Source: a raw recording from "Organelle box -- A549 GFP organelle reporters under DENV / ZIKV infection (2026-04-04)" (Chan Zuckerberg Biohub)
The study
Live A549 human lung adenocarcinoma cells, each well carrying one GFP-tagged organelle marker, were imaged every 6 h on a spinning-disk confocal, uninfected or infected with Dengue or Zika virus. The GOLGA2 line has two wells per condition and 18 filmed fields per condition.

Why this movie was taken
It is one field of many (Dengue condition, well B2) in a collection made to follow organelles and cell shape during infection; it was not chosen for what it shows. Left: GFP-tagged GOLGA2, a Golgi marker, as the archive's maximum projection, which may not span the whole cell depth; gamma 0.7, reduced in size, and the brightest parts can saturate. Right: label-free phase of the same field, one plane, reconstructed from brightfield. 0.352 µm per pixel. Five frames, at 0, 6, 12, 18 and 24 h after the first; filming began a few hours after virus was added, exact delay and dose not given. No channel reports which cells are infected. Cells can move, divide or detach unseen between frames. Contrast is fixed; bleaching, drift and focus are uncorrected. Uninfected (B1, B4) and Zika (B3, B6) fields serve for comparison.

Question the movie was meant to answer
Do the Golgi marker's distribution and brightness, and the cells' shape, number and appearance in phase, change over 24 h in a Dengue-infected well, and if so, how?

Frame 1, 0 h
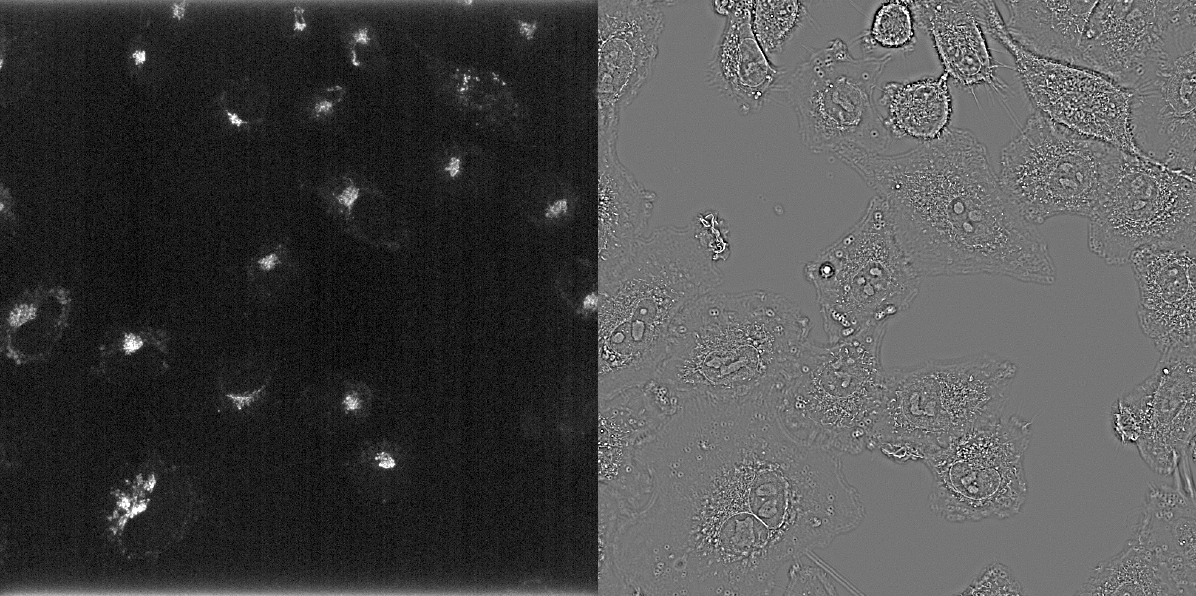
These A549 lung carcinoma cells carry GFP on GOLGA2 (GM130), a matrix protein on the cis face of the Golgi that helps tether vesicles arriving from the ER and link stacks into a ribbon. In interphase, dynein normally gathers that ribbon along microtubules near the centrosome, beside the nucleus. Dengue virus depends on this pathway: in other work its RNA replicates on remodelled ER membranes, and new virions bud into the ER and pass through the Golgi, where furin matures them. The experiment asks whether infection disturbs this organelle or the cells.

At this point, most cells keep a single compact Golgi beside the nucleus, in one case draped along the nuclear edge as a crescent. The population already varies: a very large, apparently binucleate cell has a broad, lobed Golgi, an elongated cell has scattered elements, and another has fainter marker encircling its nucleus. Such variety could reflect cell size, cell-cycle stage or marker level, so it is not evidence of infection. In phase, most cells are flat and well spread, with clear nucleoli and open ground between groups; two compact, rounded cells may be dividing or weakly attached. With virus present only hours, this is an early reference state, not a true uninfected baseline.

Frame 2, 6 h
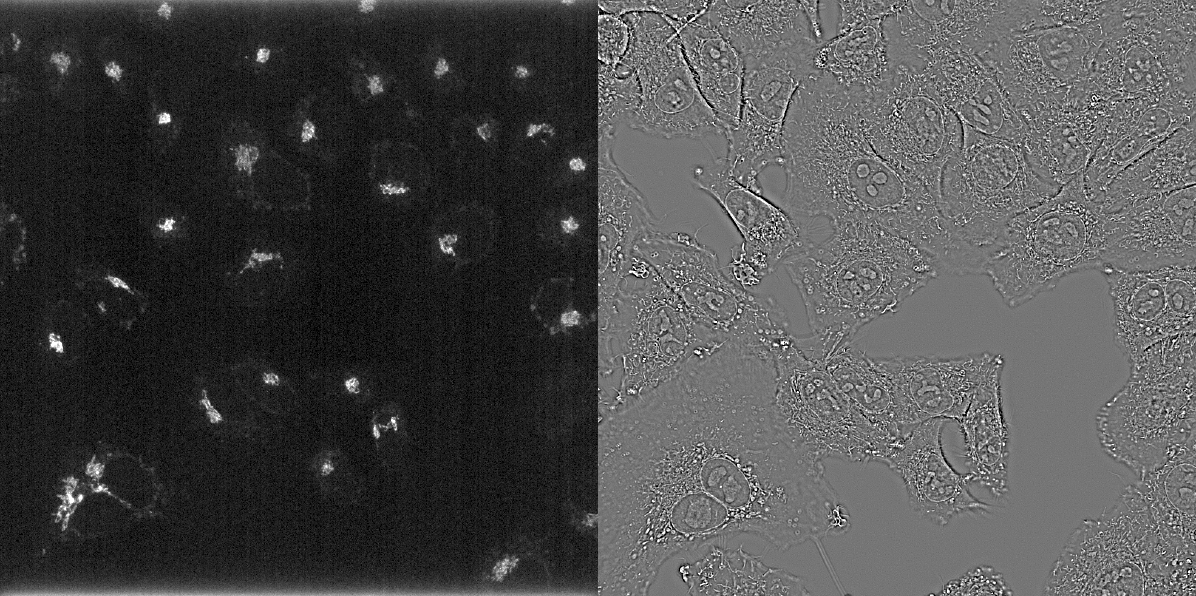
The population is denser, and Golgi organisation is largely intact. Discrete Golgi bodies rise from roughly 20 to 30, and cells now pack one side of the field, so growth has not visibly stalled. Division alone is unlikely to explain so large a gain in 6 h, so migration into view probably contributes. Cells moved by very different amounts: one large cell with several prominent nucleoli travelled about 40 µm, the binucleate cell about 16 µm in the same direction, and a cell at the margin of the open ground hardly moved. That points to active crawling more than to the whole field shifting. The two compact cells are no longer identifiable as round, which fits respreading or completed division, but neither was seen.

Most cells keep one juxtanuclear Golgi of similar brightness, and several now have ribbons stretched along the nucleus. The binucleate cell's Golgi has extended a strand between its two nuclei, with faint elements encircling one of them. This is probably ribbon remodelling around paired nuclei, since the cell was already unusual at 0 h. Without dispersal, marker loss or widespread rounding, this field shows no clear infection effect yet, although infected cells could be present with normal-looking Golgi.

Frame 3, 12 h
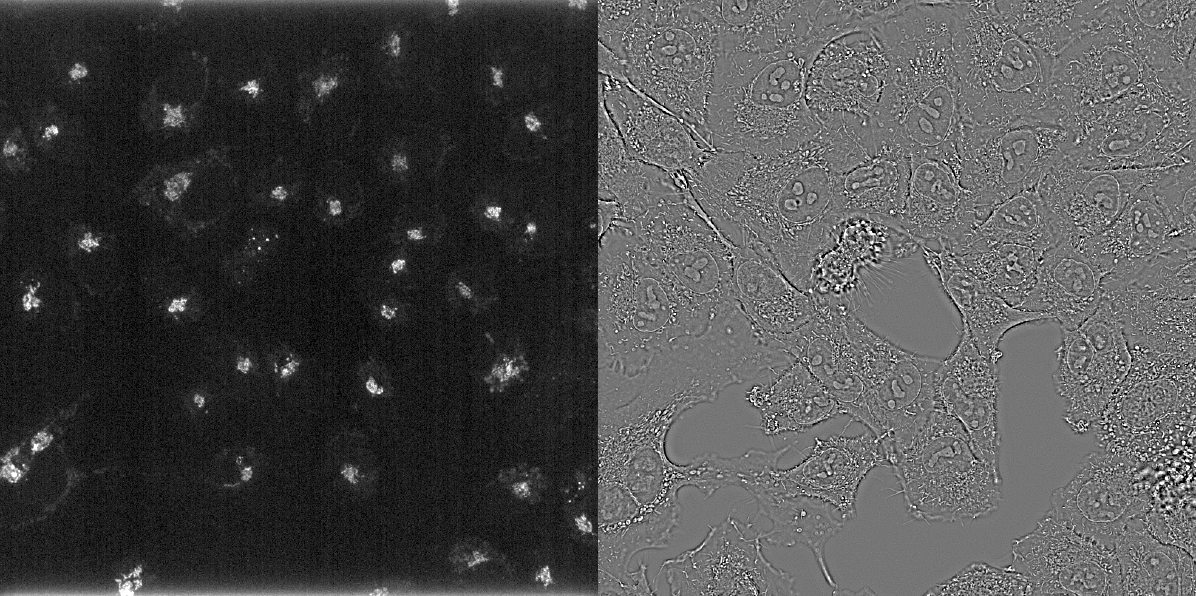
Most cells keep an intact Golgi, but two places now carry GOLGA2 as scattered puncta with no main ribbon. Each lies where phase shows a coarse, contracted cell mass, one two-lobed and bordering the central gap with fine fibres still reaching over the substrate, the other at the field's edge. Golgi break-up with rounding fits apoptosis, where caspases cut Golgi matrix proteins in other systems, or mitosis, where CDK1 phosphorylates GM130 and the ribbon vesiculates. The rough, lumpy texture favours death, but the two lobes could also be a dividing cell or two cells pressed together. No division or detachment was seen, and infection cannot be assigned.

Elsewhere fewer ribbons are stretched along nuclei than at 6 h, with little change in their overall compactness. The binucleate cell has crawled about 25 µm, its Golgi has lost the obvious internuclear strand and its margin has drawn back, suggesting reversible remodelling. Golgi bodies number about 35. The cells that crawled furthest moved in a similar direction, while the straight edge of a neighbouring cell group along the open ground stayed put, so cell migration and division are likelier sources of the rise than a change in the area viewed. Two affected places among dozens of cells do not establish a Dengue effect, since uninfected fields also show occasional rounded cells with a dispersed Golgi.

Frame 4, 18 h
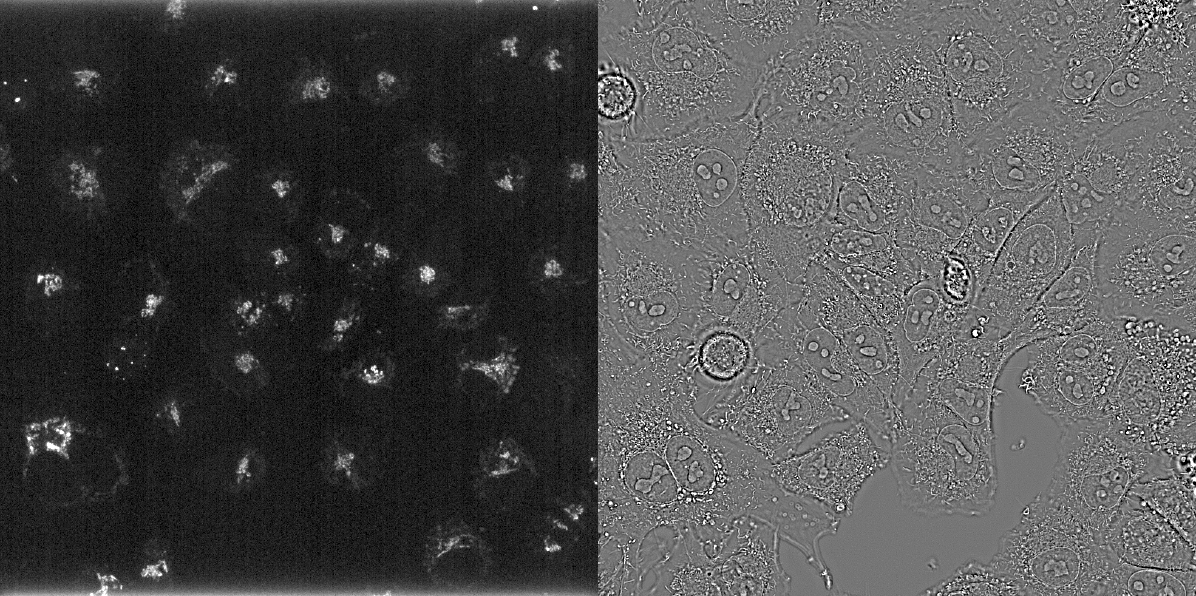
The sheet is closing over open substrate, and the interphase Golgi is starting to loosen although most cells keep it beside the nucleus. Flat cells now cover the central gap and most of the gap to its left, probably by spreading and migration with some division. Two cells have become smooth spheres with GOLGA2 reduced to a few bright puncta over faint haze. Uninfected fields contain similar spheres, so this fits mitotic rounding with Golgi vesiculation better than the rough masses at 12 h did, but no chromosome plate is clear.

The rough mass beside the central gap has left its place. A smaller, dense oval body with only tiny GOLGA2 specks lies in the newly closed area and could be its shrunken remnant or another dying cell. The mass at the field's edge is now smaller and denser, and another coarse patch sits at the top margin, so probable cell death is continuing at a low level.

Several ribbons are looser or drawn out along nuclei. The binucleate cell's Golgi has opened into bright, lobed segments beside its paired nuclei, with thin strands around them. Across the field, marker intensity within a typical Golgi is about a fifth lower than at 12 h and Golgi outlines are more irregular. A ribbon spreading out would lower its intensity in this way; marker loss, bleaching or focus could add to it. One field cannot tie this to Dengue, but the change is broader than the binucleate cell alone.

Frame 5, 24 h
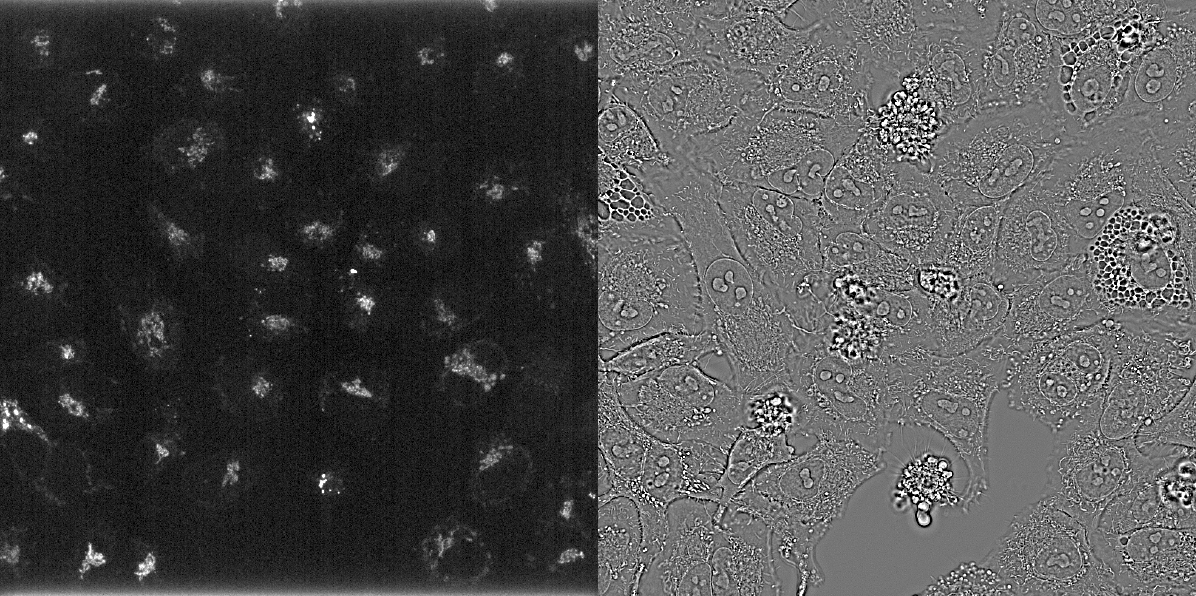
Cell damage is now obvious in phase, while most surviving cells keep a juxtanuclear but loosened Golgi. About seven cells or remnants are contracted, coarsely blebbed masses. At least two, the dense oval body and the mass at the field's edge, were already there at 18 h. The one isolated on open substrate lies where a flat cell with a normal Golgi bordered the gap at 18 h, with retraction fibres beside it, so that cell probably collapsed within 6 h. GOLGA2 in that mass and in another near the top is reduced to bright clumps and puncta; others show little marker. This fits apoptosis with Golgi break-up better than mitosis, though late-stage necrosis could look similar.

Three other cells have filled with large, tightly packed vacuoles around the nucleus. At least two still have a compact Golgi nearby, so vacuolation need not disperse it. Swollen ER or endosomes are possible sources; Zika infection produces ER-derived vacuoles and paraptosis-like death in other cells [PMC6971992], but nothing here identifies the membrane.

Both 18 h spheres are gone. One might have divided into two cells with neighbouring Golgi bodies, or become a nearby mass with faint puncta. The binucleate cell's Golgi remains bright and lobed. Marker intensity in a typical Golgi remains about a quarter below 0 h. Two other Dengue fields, one from a second well, show the same dimming, masses and packed vacuoles; two uninfected fields show only slight dimming, few masses and no packed vacuoles. That favours an infection effect, without showing which cells are infected.

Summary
GOLGA2 marks the cis-Golgi, where cargo from the ER, including new Dengue virions in other work, enters the secretory pathway. Interphase cells usually gather this Golgi into one ribbon beside the nucleus, and most cells here kept that position throughout. Between 0 and 6 h the visible Golgi bodies rose from about 20 to 30 as the field filled by cell migration and probable division. At 12 h fewer ribbons were stretched, while two coarse, contracted masses held only scattered puncta. By 18 h flat cells had covered the central gap, and Golgi bodies had become looser and dimmer. Two smooth spheres then held a few puncta, consistent with mitotic vesiculation but not proof of it, and a few dense masses remained. At 24 h about seven contracted, blebbed masses were present, at least two of them carried over from 18 h, some with clumped GOLGA2, probably dying cells. Three other cells were packed with vacuoles. The surviving sheet remained spread around one main patch of open substrate.

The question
The movie answers partly: it shows change, and the comparison fields make a Dengue contribution likely without proving it. The marker stays juxtanuclear in most cells (all frames), and full dispersal or clumping is confined to a few rounded or contracted cells (12, 18 and 24 h). From 18 h ribbons are looser, and intensity within a typical Golgi is about a quarter below 0 h. Two other Dengue fields, one from a second well, dim by a similar amount; two uninfected fields dim by only about a tenth, and one Zika field is already dimmer at 12 h. Spreading of the ribbon probably explains part of this, since signal summed per Golgi falls in uninfected cells too. In other cell types GM130 staining expands after Dengue or Zika infection [PMC8648732]. Golgi number doubles to about 40, as in the uninfected fields, with movement in and out of view confounding it. Phase changes most at 24 h: strongly textured areas, mostly blebbed masses and vacuoles, cover about 5 to 11% of the three Dengue fields and about 1% of the two uninfected ones. The Zika field also has many masses. Few wells, bleaching, focus and the missing infection marker limit the conclusion.

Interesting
1. Three cells at 24 h contain packed perinuclear vacuoles, and at least two keep a compact Golgi nearby. Similar cells appear in two other Dengue fields but not in two uninfected ones. The swelling may arise in ER or endosomes and spare the cis-Golgi. The vacuoles are clear, their source unknown. Live ER and late-endosome markers, with viral NS3 or dsRNA staining afterwards, would test this.

2. The binucleate cell keeps a bright, lobed Golgi near both nuclei, with a strand between them at 6 h that is gone at 12 h. Its paired nuclei may share a ribbon organised by several centrosomes. Multinucleate cells in an uninfected field also have broad, lobed Golgi, so infection is not needed. Remodelling is fairly certain, the mechanism a guess. Centrosome and microtubule labelling with minute-scale imaging would test it.

3. Several of the 24 h masses lie close together in the crowded centre. This could reflect local viral spread, crowding or chance, so confidence is low. Spatial statistics across all Dengue, Zika and uninfected fields, with caspase and viral-antigen labelling, would separate these.

